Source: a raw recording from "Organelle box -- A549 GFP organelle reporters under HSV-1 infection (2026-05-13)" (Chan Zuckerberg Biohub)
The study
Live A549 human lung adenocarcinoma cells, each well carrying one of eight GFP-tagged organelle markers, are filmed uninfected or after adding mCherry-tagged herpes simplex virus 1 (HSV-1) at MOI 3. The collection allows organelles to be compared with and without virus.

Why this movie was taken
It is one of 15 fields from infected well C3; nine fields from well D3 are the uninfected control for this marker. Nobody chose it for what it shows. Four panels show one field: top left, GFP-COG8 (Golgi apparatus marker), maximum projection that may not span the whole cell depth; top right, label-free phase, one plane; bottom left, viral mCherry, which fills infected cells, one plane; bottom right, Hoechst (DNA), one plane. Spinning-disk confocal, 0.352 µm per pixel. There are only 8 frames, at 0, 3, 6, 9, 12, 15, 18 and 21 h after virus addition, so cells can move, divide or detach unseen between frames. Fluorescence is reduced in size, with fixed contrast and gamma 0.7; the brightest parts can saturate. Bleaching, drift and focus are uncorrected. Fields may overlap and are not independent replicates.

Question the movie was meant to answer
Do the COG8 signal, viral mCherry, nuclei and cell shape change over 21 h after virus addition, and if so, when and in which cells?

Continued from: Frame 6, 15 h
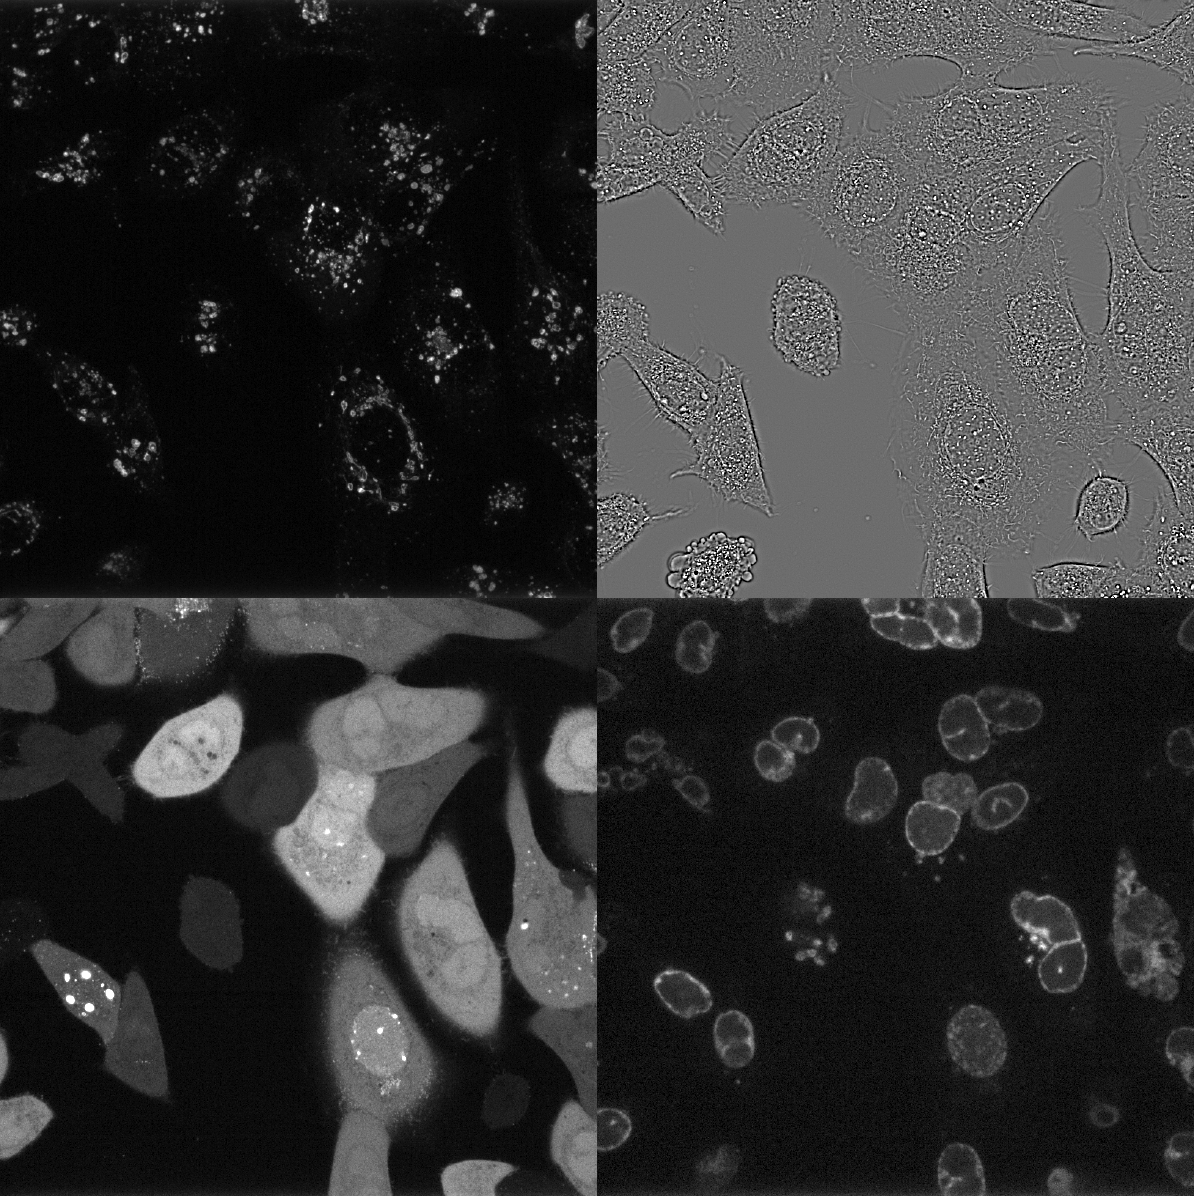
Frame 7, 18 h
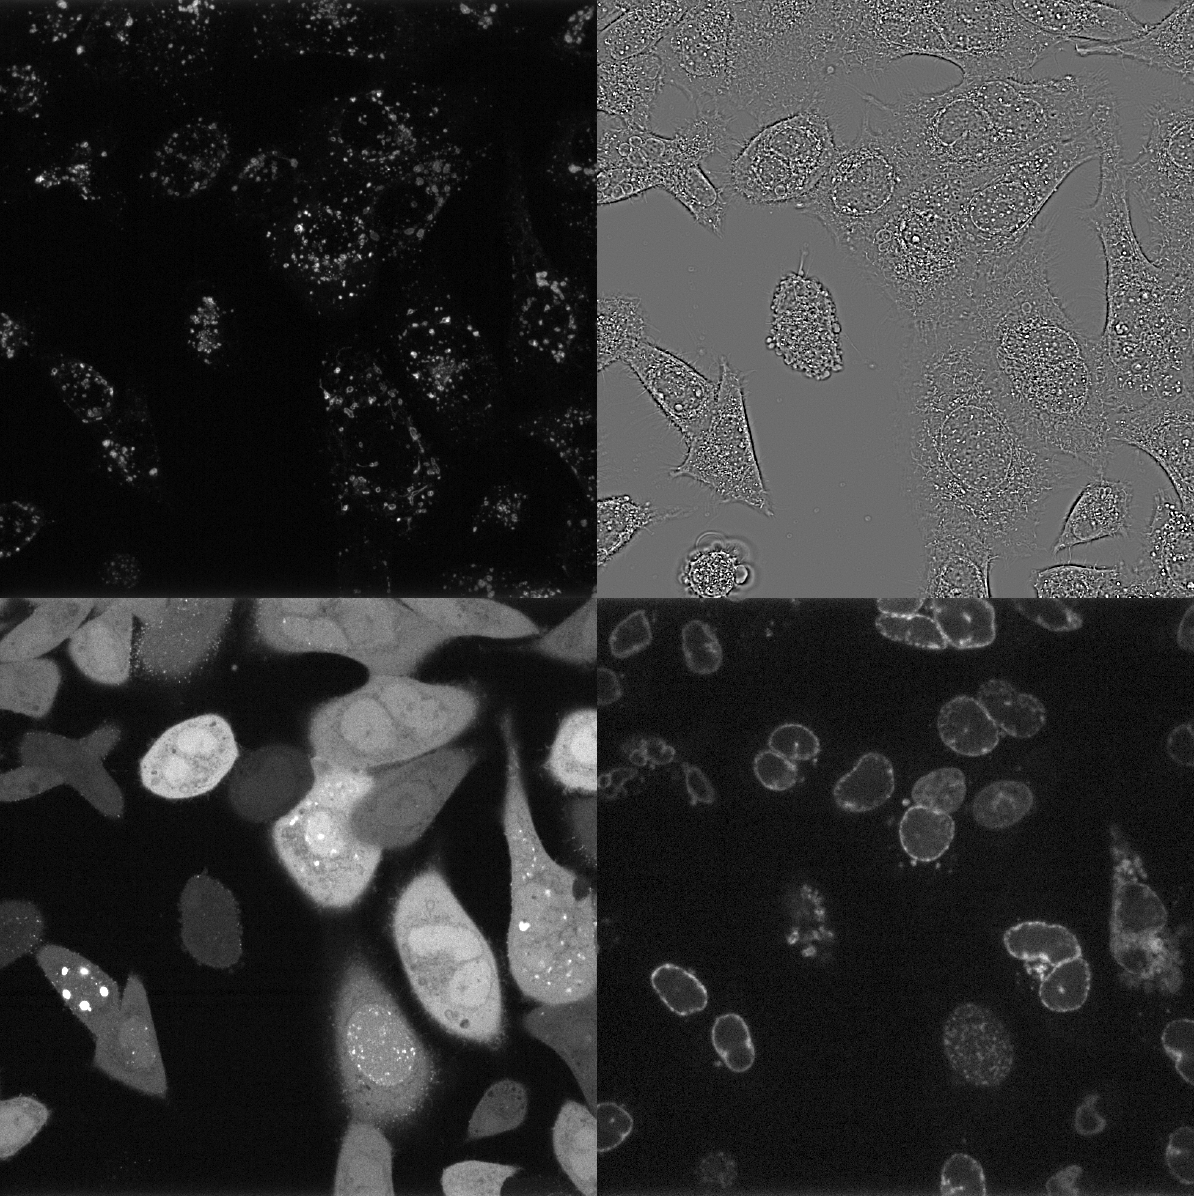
Infection is now in a late phase: Golgi material is spread through the cytoplasm and nuclei remain swollen. In the gap-edge cell, COG8's broken ring has loosened into scattered, hollow-looking pieces, and in the upper binucleate cell they surround both nuclei, consistent with vesiculated Golgi membranes that still hold COG8. In human fibroblasts, HSV-1 also fragments the Golgi at its last stage, as glycoprotein-bearing membranes spread [PMC7948757].

mCherry rises further in the right-hand binucleate cell, most clearly in its nuclei, and vacuoles appear. The gap-edge nucleus grows from about 470 to 620 µm² and its chromatin turns from rimmed to speckled, while its few large mCherry foci give way to many small ones. That weakens the 12 h idea of steady coalescence, though the single plane may sample different foci.

Lagging cells continue to progress. The small rounded cell respreads as mCherry rises. The dim cell beside the central bright patch keeps a large, sharply rimmed nucleus while its mCherry barely climbs, so nuclear remodelling does not scale with reporter level.

The upper-left bright cell rounds up, its outline shrinking by about a fifth. The isolated cell keeps its area and its fragmented DNA while mCherry rises by about 40%, so it is still expressing viral protein despite a rougher surface. The mCherry-negative blebbed cell shrinks further.

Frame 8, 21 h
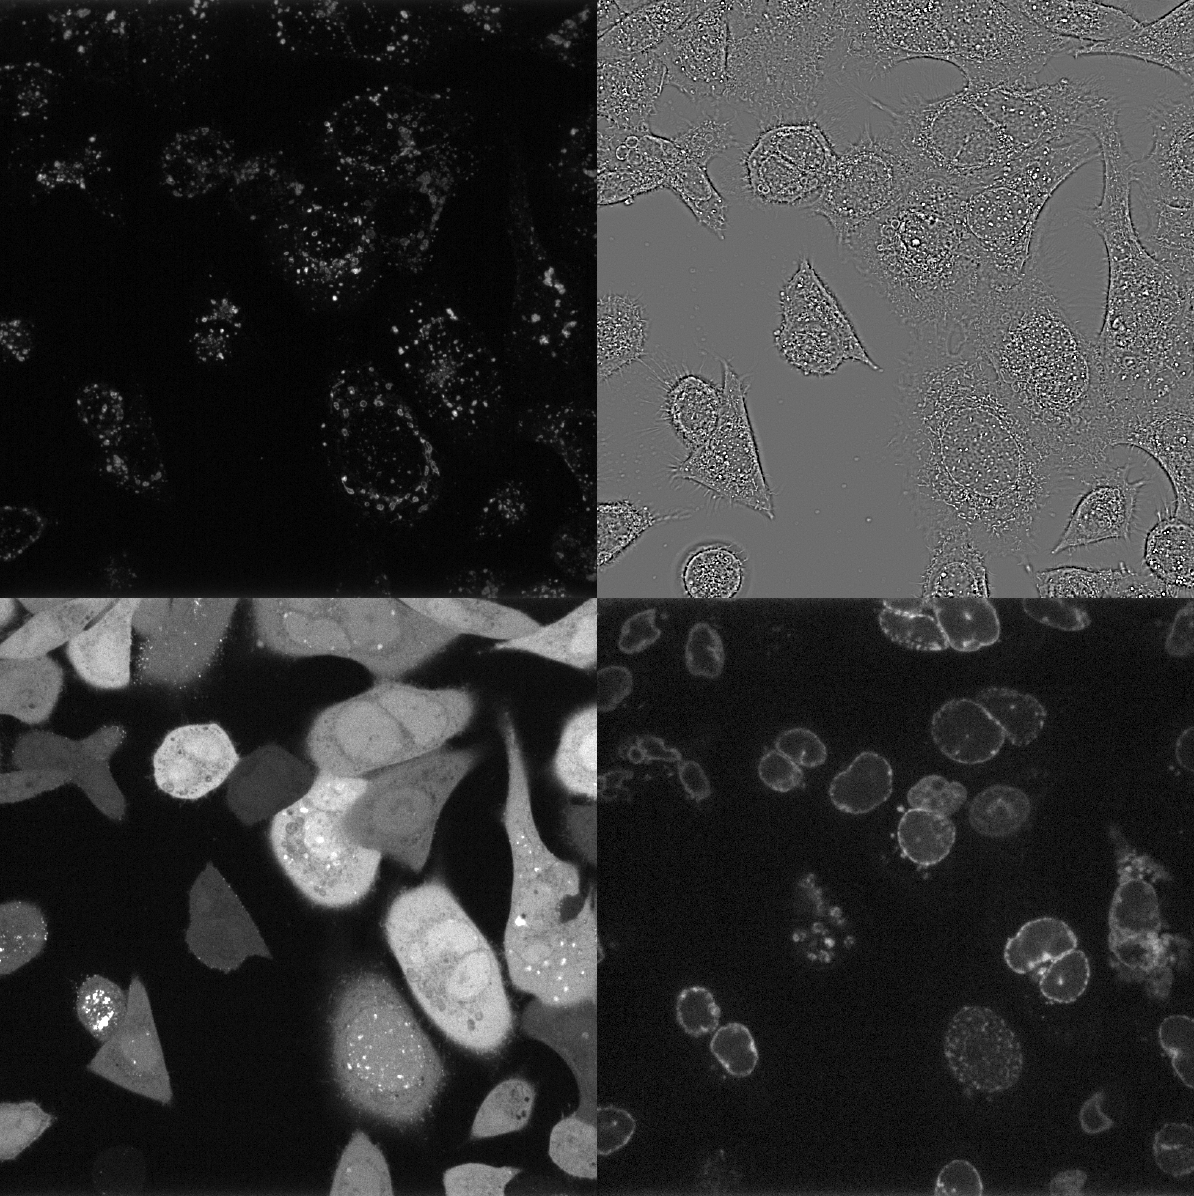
Infected cells are entering late cytopathic change, at very different rates. The spindle cell loses its spread shape and rounds up on retraction fibres, and its few large mCherry blobs become a dense pack of foci, nearly all within the nuclear outline. The upper-left bright cell rounds further, while vacuoles multiply in the central bright and right-hand binucleate cells, probably swollen endosomes or secretory membranes.

The gap-edge cell stays attached as its nucleus reaches about 750 µm², some 2.7 times its size at 0 h. Its COG8 forms a looser ring of hollow vesicles around the nucleus, which suggests swollen Golgi remnants still holding COG8. COG8 drops by about 15% in the upper binucleate cell over this interval. Signal in uninfected fields is almost flat over the same 3 h, so bleaching alone is unlikely, and COG8 loss or dispersal out of detection probably contributes.

Lagging cells still gain mCherry, roughly doubling in the far-left and small rounded cells; the latter's DNA remains a crescent.

The isolated cell respreads with fragmented DNA and mCherry still rising, so failed division has not killed it. The blebbed cell becomes smooth and round with faint DNA, and weak mCherry appears in it for the first time. Viral expression would mean it was still alive recently, but its fate stays open.

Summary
HSV-1 replicates in the nucleus and uses secretory membranes for glycoprotein processing and envelopment, so infection can reshape both nucleus and Golgi. COG8, part of a Golgi tethering complex, shows where that machinery sits. At 0 h most cells had compact or crescent-shaped juxtanuclear Golgi, smooth nuclei and no clear viral mCherry. At 3 h Golgi shapes changed in opposite directions, as they also do in uninfected cells, with mCherry still undetectable. By 6 h a handful of cells expressed mCherry, some nuclei had rimmed chromatin, and cells across the sheet had retracted. Around 9 h two cells seemed to divide and by 12 h had probably failed, leaving several small nuclei or DNA fragments. From 9 to 15 h expression spread through most of the sheet, many cells respread, nuclei enlarged with cleared interiors (probably replication compartments), and COG8 broke into separate, often hollow pieces. By 18–21 h these pieces were scattered, suggesting swollen Golgi remnants. Vacuoles appeared and a few bright cells rounded up, but most infected cells stayed attached and lagging cells were still gaining mCherry.

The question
Largely answered. All four features change, and three uninfected fields do not change in these ways. mCherry crosses threshold between 3 and 6 h in a few cells, is widespread by 12 h, and keeps rising unevenly to 21 h. Strongly rimmed nuclei rise from none at 0–3 h to about a third at 12 h and half from 15 h, but stay rare in uninfected fields; the gap-edge nucleus was rimmed before its mCherry was detectable and grew 2.7-fold. Separate COG8 pieces rise from about 150 at 3 h to 400 at 21 h, and total COG8 signal falls about 60% from 0 h. Uninfected fields keep compact ribbons and lose only 4–20% while their cells multiply, so bleaching alone does not explain the loss. Cell shape changes by retraction at 6 h, partial respreading by 12 h and late rounding at 18–21 h. Limits: 3 h gaps hide event order, single planes depend on focus, and infected and uninfected fields each come from one well.

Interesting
1. Contraction at 6 h included mCherry-negative cells and opened bare area from about 17% to 30% of the field. Two other infected fields also opened, while uninfected fields kept closing. Individual cells respread, but a quarter of the field stayed bare at 21 h. This points to an early effect of virus exposure ahead of the reporter, not to imaging. Good confidence in the link, low in the mechanism; UV-inactivated virus and more wells filmed every few minutes would separate entry from viral gene expression.

2. Two pairs of separate cells became shared mCherry outlines with touching nuclei by 9–12 h, while the central bright cell kept sharp borders with dim neighbours. Fusion may be selective. Moderate confidence, since overlap is possible; test with mixed cells carrying two cytoplasmic dyes, membrane labelling and z-stacks.

3. The dim cell beside the central bright patch has a rimmed nucleus from 9 h that grows from about 255 to 430 µm² by 21 h, yet its mCherry stays below a fifth of the bright cell's. Viral DNA replication may be uncoupled from reporter output, or infection may stall late. Low to moderate confidence, from one cell; stain for ICP4 and ICP8, label new DNA with EdU, and compare with late proteins.

